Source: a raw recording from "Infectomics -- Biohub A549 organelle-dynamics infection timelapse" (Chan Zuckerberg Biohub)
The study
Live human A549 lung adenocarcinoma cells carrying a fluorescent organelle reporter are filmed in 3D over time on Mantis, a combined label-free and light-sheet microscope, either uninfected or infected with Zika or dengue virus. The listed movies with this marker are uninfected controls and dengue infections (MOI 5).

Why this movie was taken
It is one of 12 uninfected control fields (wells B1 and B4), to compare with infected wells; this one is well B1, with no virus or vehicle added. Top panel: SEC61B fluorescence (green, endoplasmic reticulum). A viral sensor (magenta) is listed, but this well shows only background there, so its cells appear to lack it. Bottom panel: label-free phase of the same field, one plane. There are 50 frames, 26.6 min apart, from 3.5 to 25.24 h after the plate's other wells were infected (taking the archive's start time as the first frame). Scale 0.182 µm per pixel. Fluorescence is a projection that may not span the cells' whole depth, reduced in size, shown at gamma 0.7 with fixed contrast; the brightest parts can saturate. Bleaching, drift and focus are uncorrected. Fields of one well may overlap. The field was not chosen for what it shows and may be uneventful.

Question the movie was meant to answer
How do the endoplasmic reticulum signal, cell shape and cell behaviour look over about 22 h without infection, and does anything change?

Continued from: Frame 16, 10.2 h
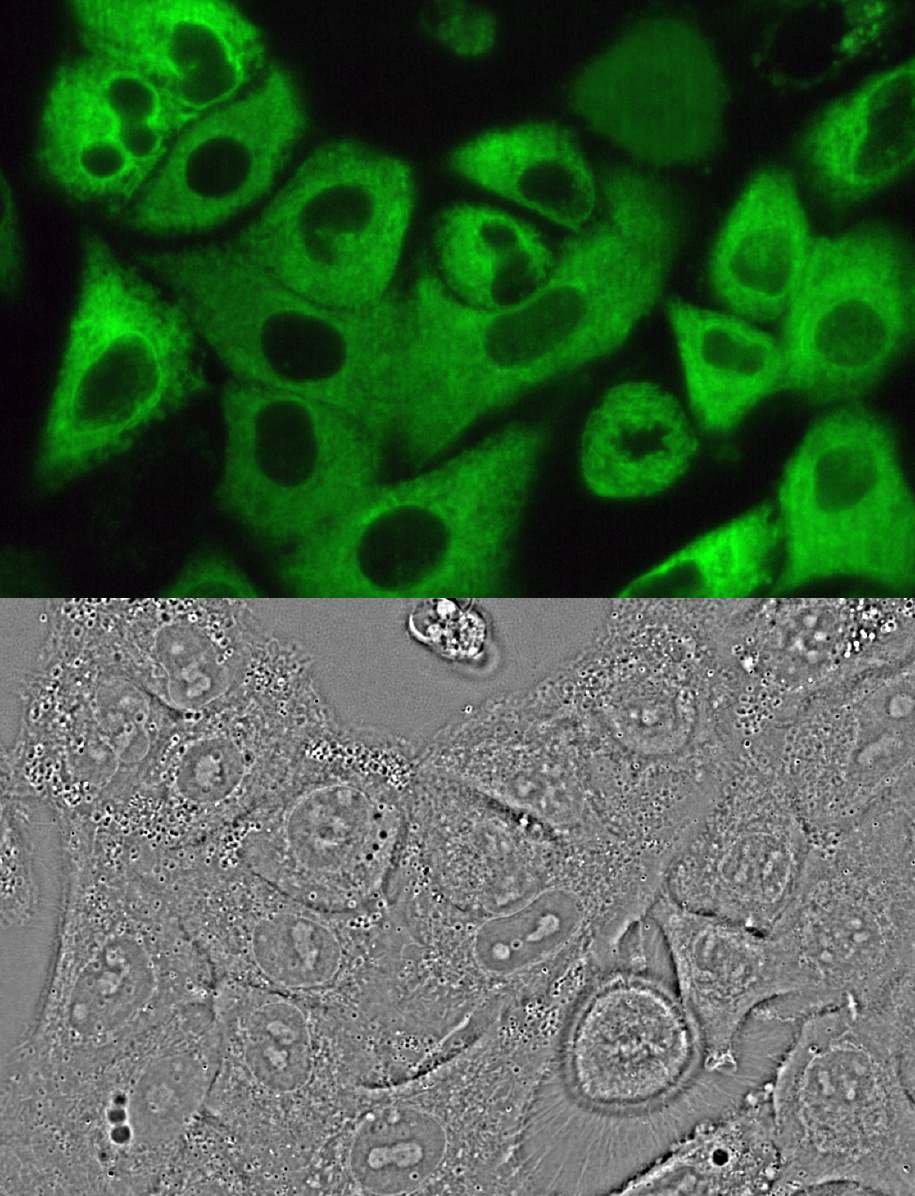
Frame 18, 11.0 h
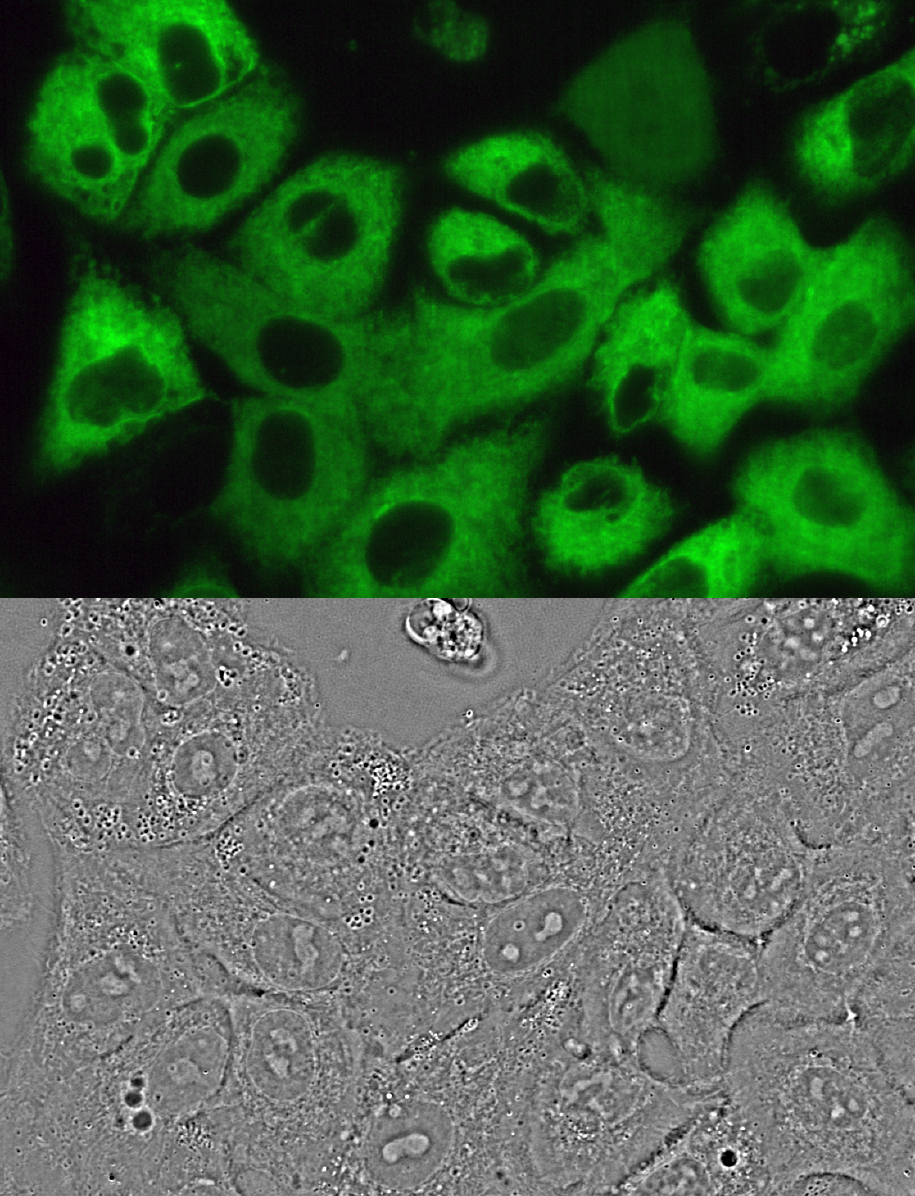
The fourth mitotic cell divides and starts rebuilding two interphase cells. The sphere at 10.2 h has become two separate, flattening daughters by 10.6 h, so anaphase and furrowing fell within under half an hour and the sphere was probably already near metaphase. The daughters respread over the ground the mother vacated, probably guided by its retraction fibres. Their ragged, ER-free chromosome areas face each other, with most ER on the far sides. By 11.0 h ER rims the upper nucleus and nucleolus-like bodies appear in phase, while ER strands still cross the lower nucleus, so sisters can differ in nuclear shape.

In the first pair, the lobed lower nucleus becomes a single kidney shape by 10.6 h and stays so, suggesting that its post-mitotic folds are resolving.

The cell below the upper cluster shows its ER notch as a thin bar across the nucleus. This could be its old envelope fold seen edge-on, or a prophase indentation like the ER tongue in the first divider, which also appeared while nucleoli were still visible. Nucleolus-like bodies remain at 11.0 h but are less sharp than at 9.7 h, so early mitotic entry is possible.

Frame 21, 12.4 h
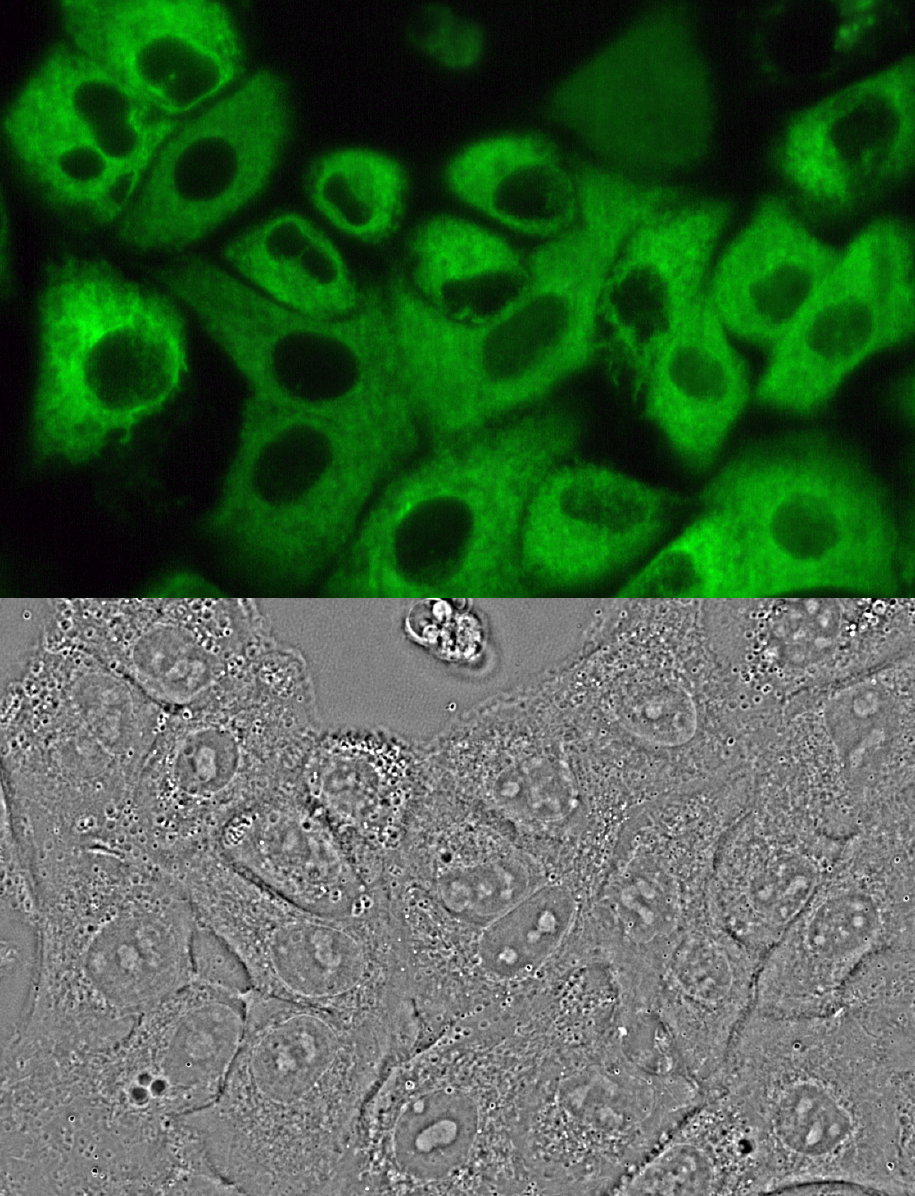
A fifth cell, the one below the upper cluster, divides. The ER bar across its nucleus at 11.0 h was probably envelope indentation in prophase, as may have happened in the first divider, though an older fold there remains possible. By 11.5 h the cell is a sphere fringed with retraction fibres and its nucleoli are gone, and by 11.9 h it has become two daughters with small ER-free patches. By 12.4 h these have enlarged into nuclear outlines with nucleolus-like bodies; an ER strand still splits the lower one.

The previous pair diverges further. The lower sister loses its ER strands and gains a smoother nucleus, while the upper one, smoothly rimmed at 11.5 h, looks ragged by 12.4 h. ER threads from it toward its sister at 11.9 h may follow a remaining intercellular bridge or retraction fibres.

The bright edge cell's nucleus rounds up, but it retains nucleoli.

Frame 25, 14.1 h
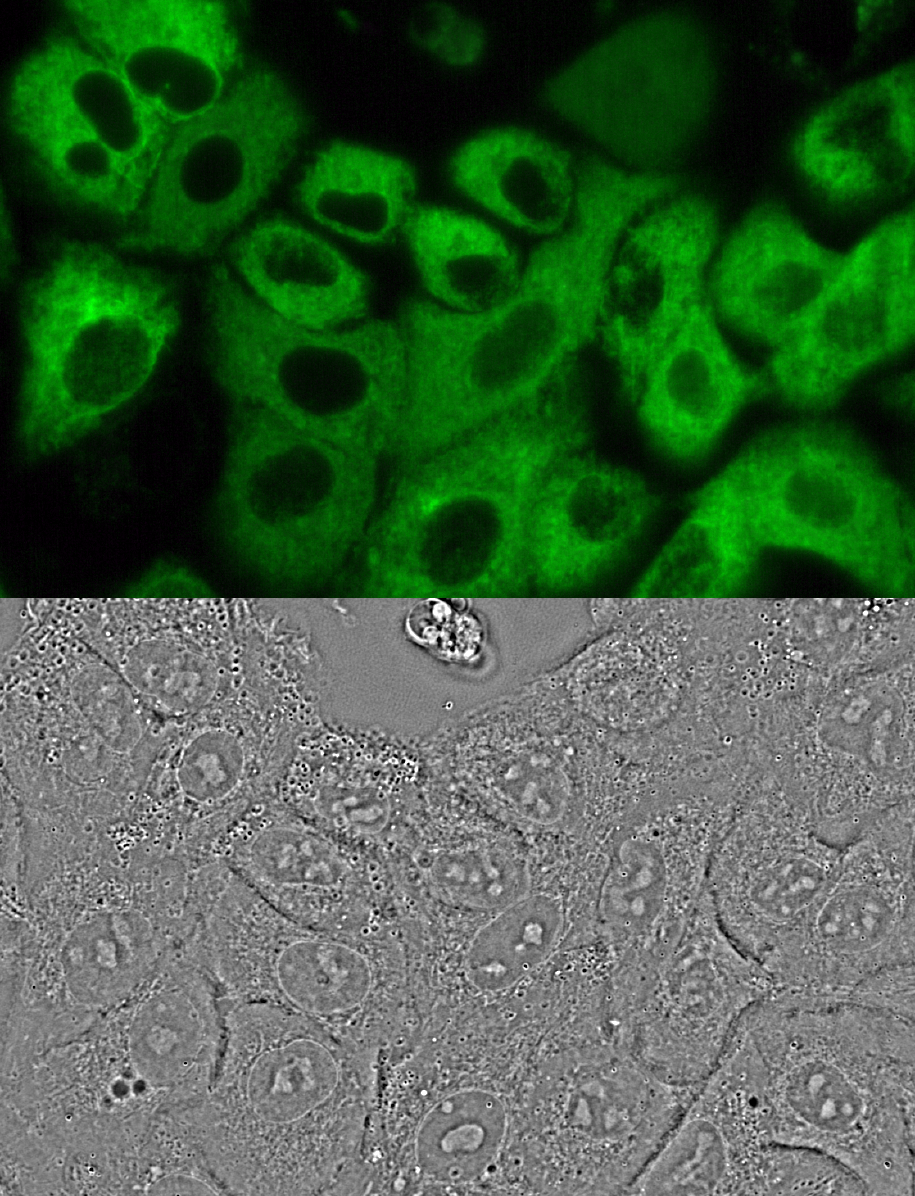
No new division begins visibly in this interval; the recent daughters respread and rebuild interphase nuclei, each at its own pace. In the fifth pair, the lower daughter's ER strand fades as its two openings merge into one oval. Its upper sister widens along the free edge, and its nucleus becomes kidney-shaped. Distinct nucleoli in both suggest that ribosome production is resuming.

In the fourth pair, the upper nucleus goes from deeply lobed at 12.8 h to a smoother kidney by 13.7 h. ER crosses it again at 14.1 h, but phase still shows a smooth bean, so a focal shift probably explains that, and some of the raggedness I noted at 12.4 h. The first pair's lower nucleus, which I thought was unfolding, keeps an ER-filled notch through 13.3 h, over four hours after division.

The bright edge cell spreads with nucleoli intact, so its rounder nucleus did not signal mitosis. The evenly labelled cell's nucleus now looks granular without clear nucleoli, possibly early prophase or overlying granules.

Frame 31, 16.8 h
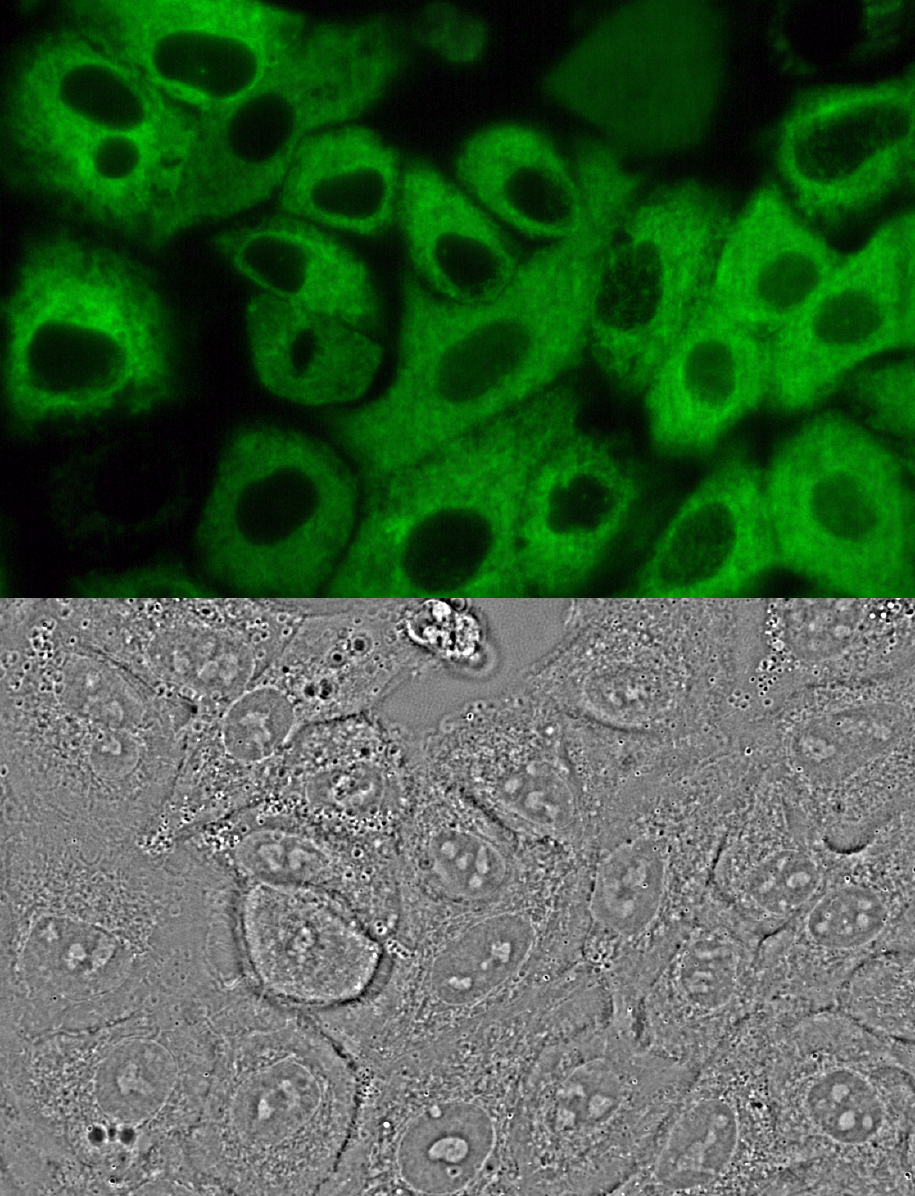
A sixth cell enters mitosis: the dim, spread cell below the fifth pair's lower daughter, the same cell that had stretched a spindle-shaped arm early on. Its ER outlines a smooth oval nucleus through 15.9 h. At 16.4 h that outline is ragged and the cell's margins have drawn in, suggesting late prophase or envelope breakdown. By 16.8 h the cell has rounded and lost its nucleoli, with ER filling all but a narrow central slit, probably an edge-on metaphase plate. No separated chromosomes or furrow are evident.

The fourth pair's lower nucleus becomes scalloped about five to six hours after division, with ER indenting it at 15.5–16.8 h. Its cell stays spread and its nucleoli remain distinct, so this is interphase nuclear folding rather than another mitosis.

The lowest cell of the upper cluster spreads along the free edge, carrying ER and dark vacuole-like bodies forward as the cell-free gap narrows, so the unwounded sheet keeps closing open space.

The first pair's lower nucleus now looks like a smooth oval, about eight hours after division, so its notch may have resolved or turned from view. The fifth pair's lower nucleus gains an ER-filled indentation instead. The evenly labelled cell stays spread with clearer nucleolus-like bodies, so its earlier granularity was probably not prophase.

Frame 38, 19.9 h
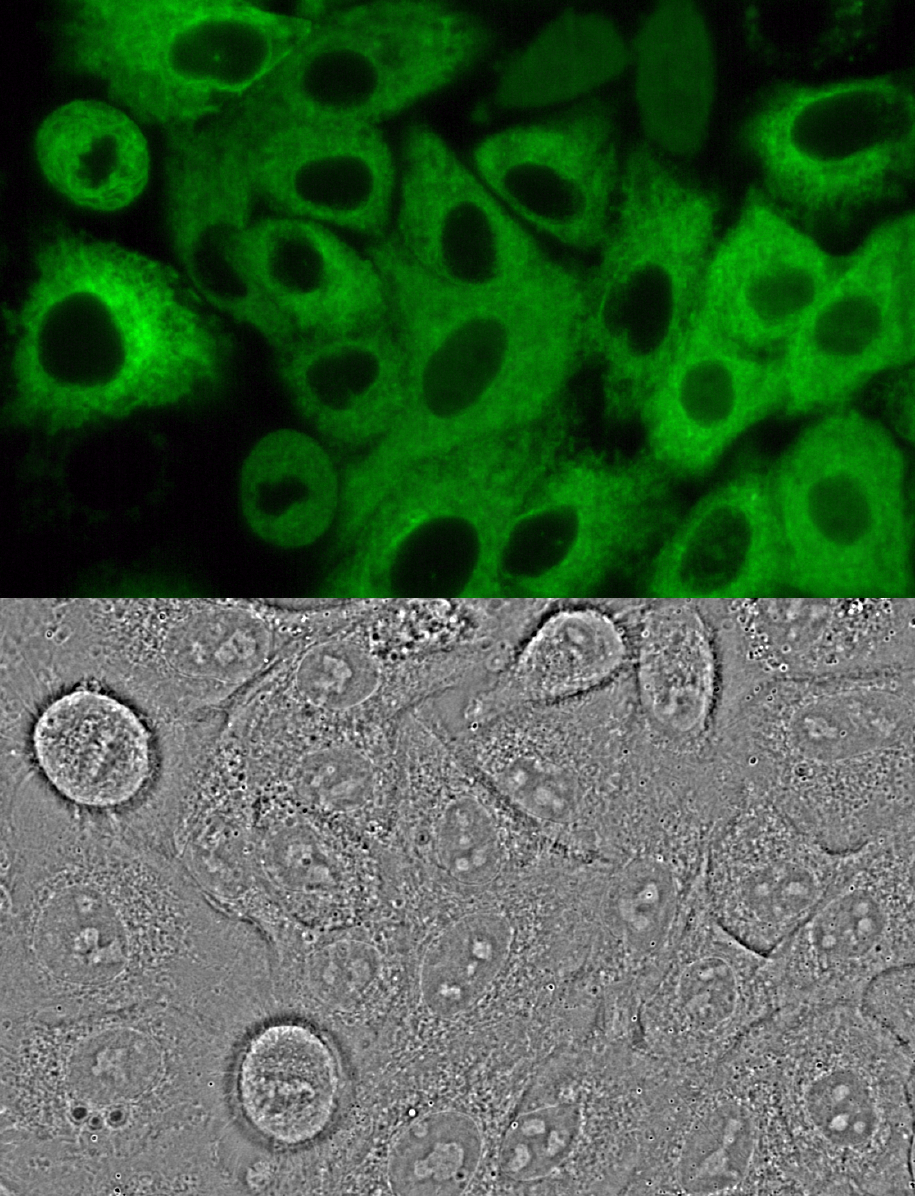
The sheet keeps cycling: two cells divide in this interval and two more enter mitosis. The sixth divider's slit was probably a metaphase plate, since by 17.3 h it is two rounded sisters. By 17.7 h ER rims their enlarging nuclei. One sister then elongates between its neighbours, while the other keeps an ER-lined notch, still visible at 19.9 h.

The evenly labelled cell contracts by 17.7 h and is two daughters by 18.6 h, which slowly elongate. Neither shows an ER-free chromosome area, and both glow as evenly as the mother, strengthening the view that its reporter is largely soluble.

At 19.5 h the upper cell with one large and one small nuclear outline is still spread. By 19.9 h it is a sphere with a single jagged clearing, so both chromatin masses entered mitosis together, as expected in shared cytoplasm, and probably share one spindle region. The large dim cell beside the vacuole-bearing cell rounds equally fast; its elongated clearing suggests prometaphase or metaphase. Neither has visibly divided. The bright edge cell remains in interphase.

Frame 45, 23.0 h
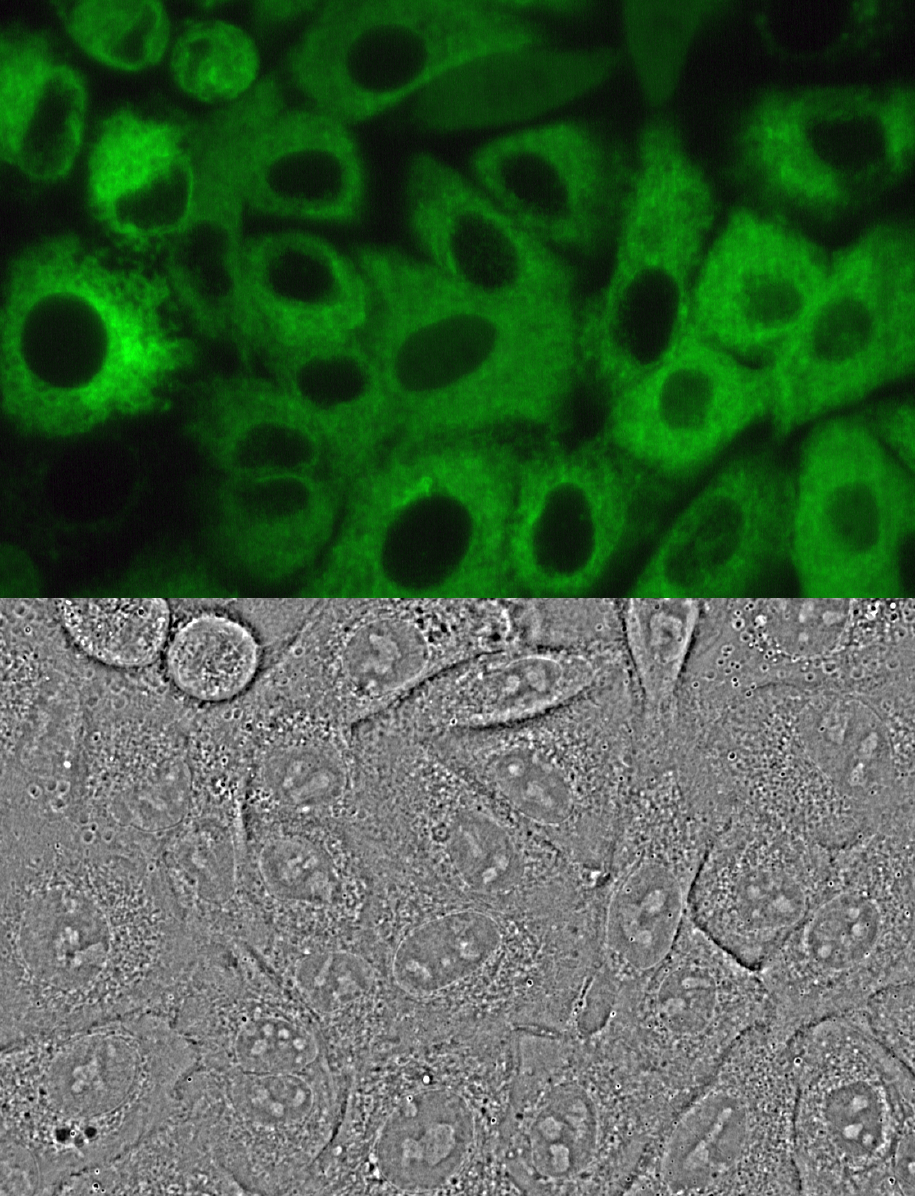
Three more divisions run in this interval, so the uninfected sheet is still proliferating. The two spheres from 19.9 h have each split by 20.4 h, and nuclear outlines re-form as the daughters flatten over the next hour. In the upper pair, the left-hand daughter first shows two separate ER-free patches, which become one waisted outline by 21.7 h, while its sister shows a single folded one. This fits a shared spindle for the mother's large and small chromatin masses, but the waist leaves open whether they fully mixed. ER in the right-hand daughter first surrounds a folded nucleus, then gathers into a bright cap on one side, probably as the nucleus shifts off-centre during respreading.

The lower daughters are clearly separate at 20.4 h but then spread with their nuclei close together across an ER-lined border; whether abscission is complete cannot be read here.

A bright upper cell is still spread at 22.1 h, a sphere with a ragged clearing at 22.6 h, and two rounded daughters by 23.0 h.

The evenly labelled daughters grow longer and more tapered. The bright edge cell stays in interphase, its brief ER narrowing around 21 h probably focal.

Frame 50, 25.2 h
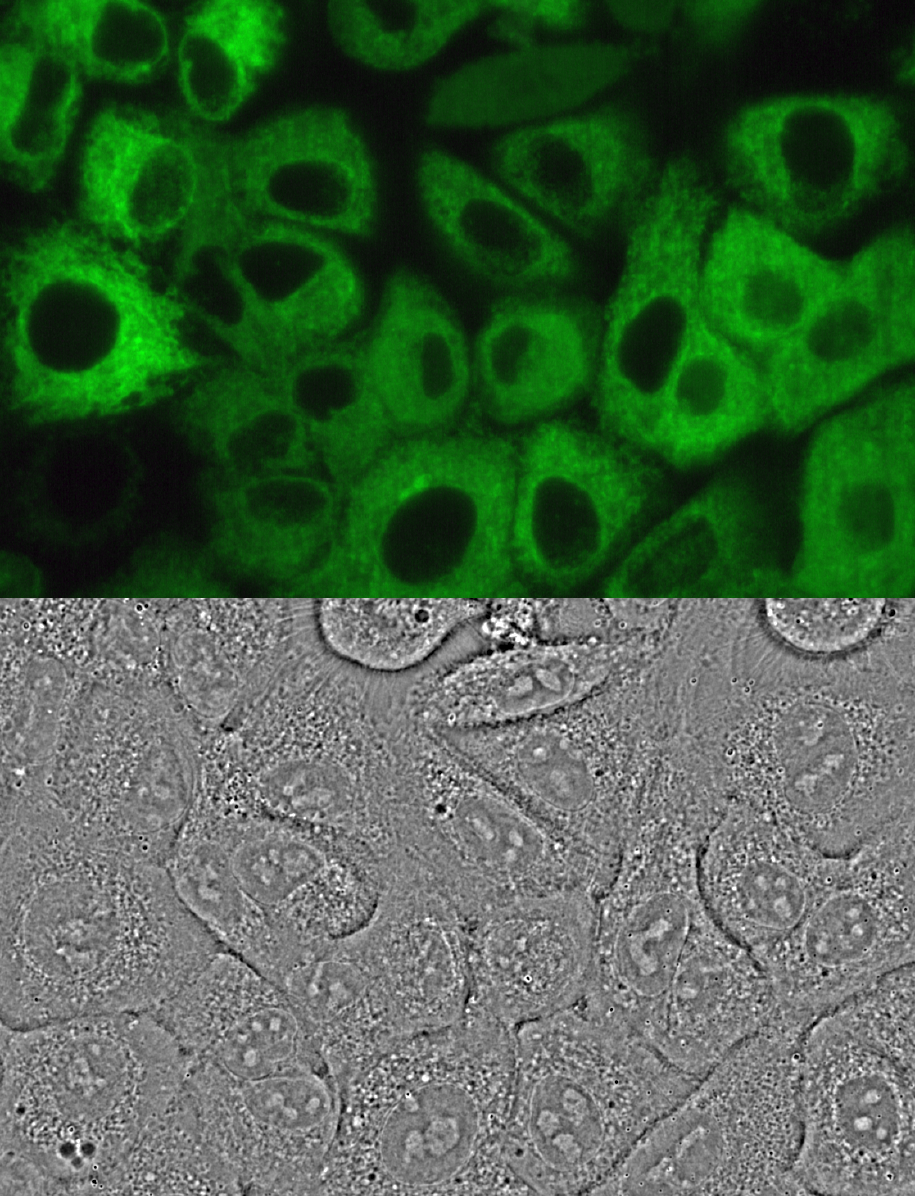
The central cell completes an eleventh visible division, and two others appear to be entering mitosis as the movie ends. Its nucleus is smooth at 23.5 h; by 23.9 h ER indents it and its nucleoli fade, a sequence resembling the first and fifth dividers and suggesting prophase. At 24.4 h it is a rounded, refractile cell with a jagged clearing, and by 24.8 h two daughters. By 25.2 h they have flattened, with asymmetric, partly indented nuclear areas, consistent with envelopes still reshaping.

The bright upper daughters respread by 23.5 h, and their ER-rimmed nuclei enlarge but look two-lobed at 24.4–24.8 h before appearing as single, notched outlines. Two cells cut by the upper edge round abruptly at 25.2 h, and retraction fibres fringe both, favouring mitosis over death, though chromosomes are not resolved. One is the cell that spread from the upper cluster; the other, nearly unlabelled, is probably the daughter from the inferred 6.2–6.6 h division, which would make its cycle about 19 h.

The bright edge cell remains in interphase and the vacuoles persist. Over about 22 h, the uninfected sheet keeps proliferating. The reporter dims by roughly a third, but ER keeps its perinuclear and spread pattern; its most drastic remodelling accompanies mitosis and reverses within hours.

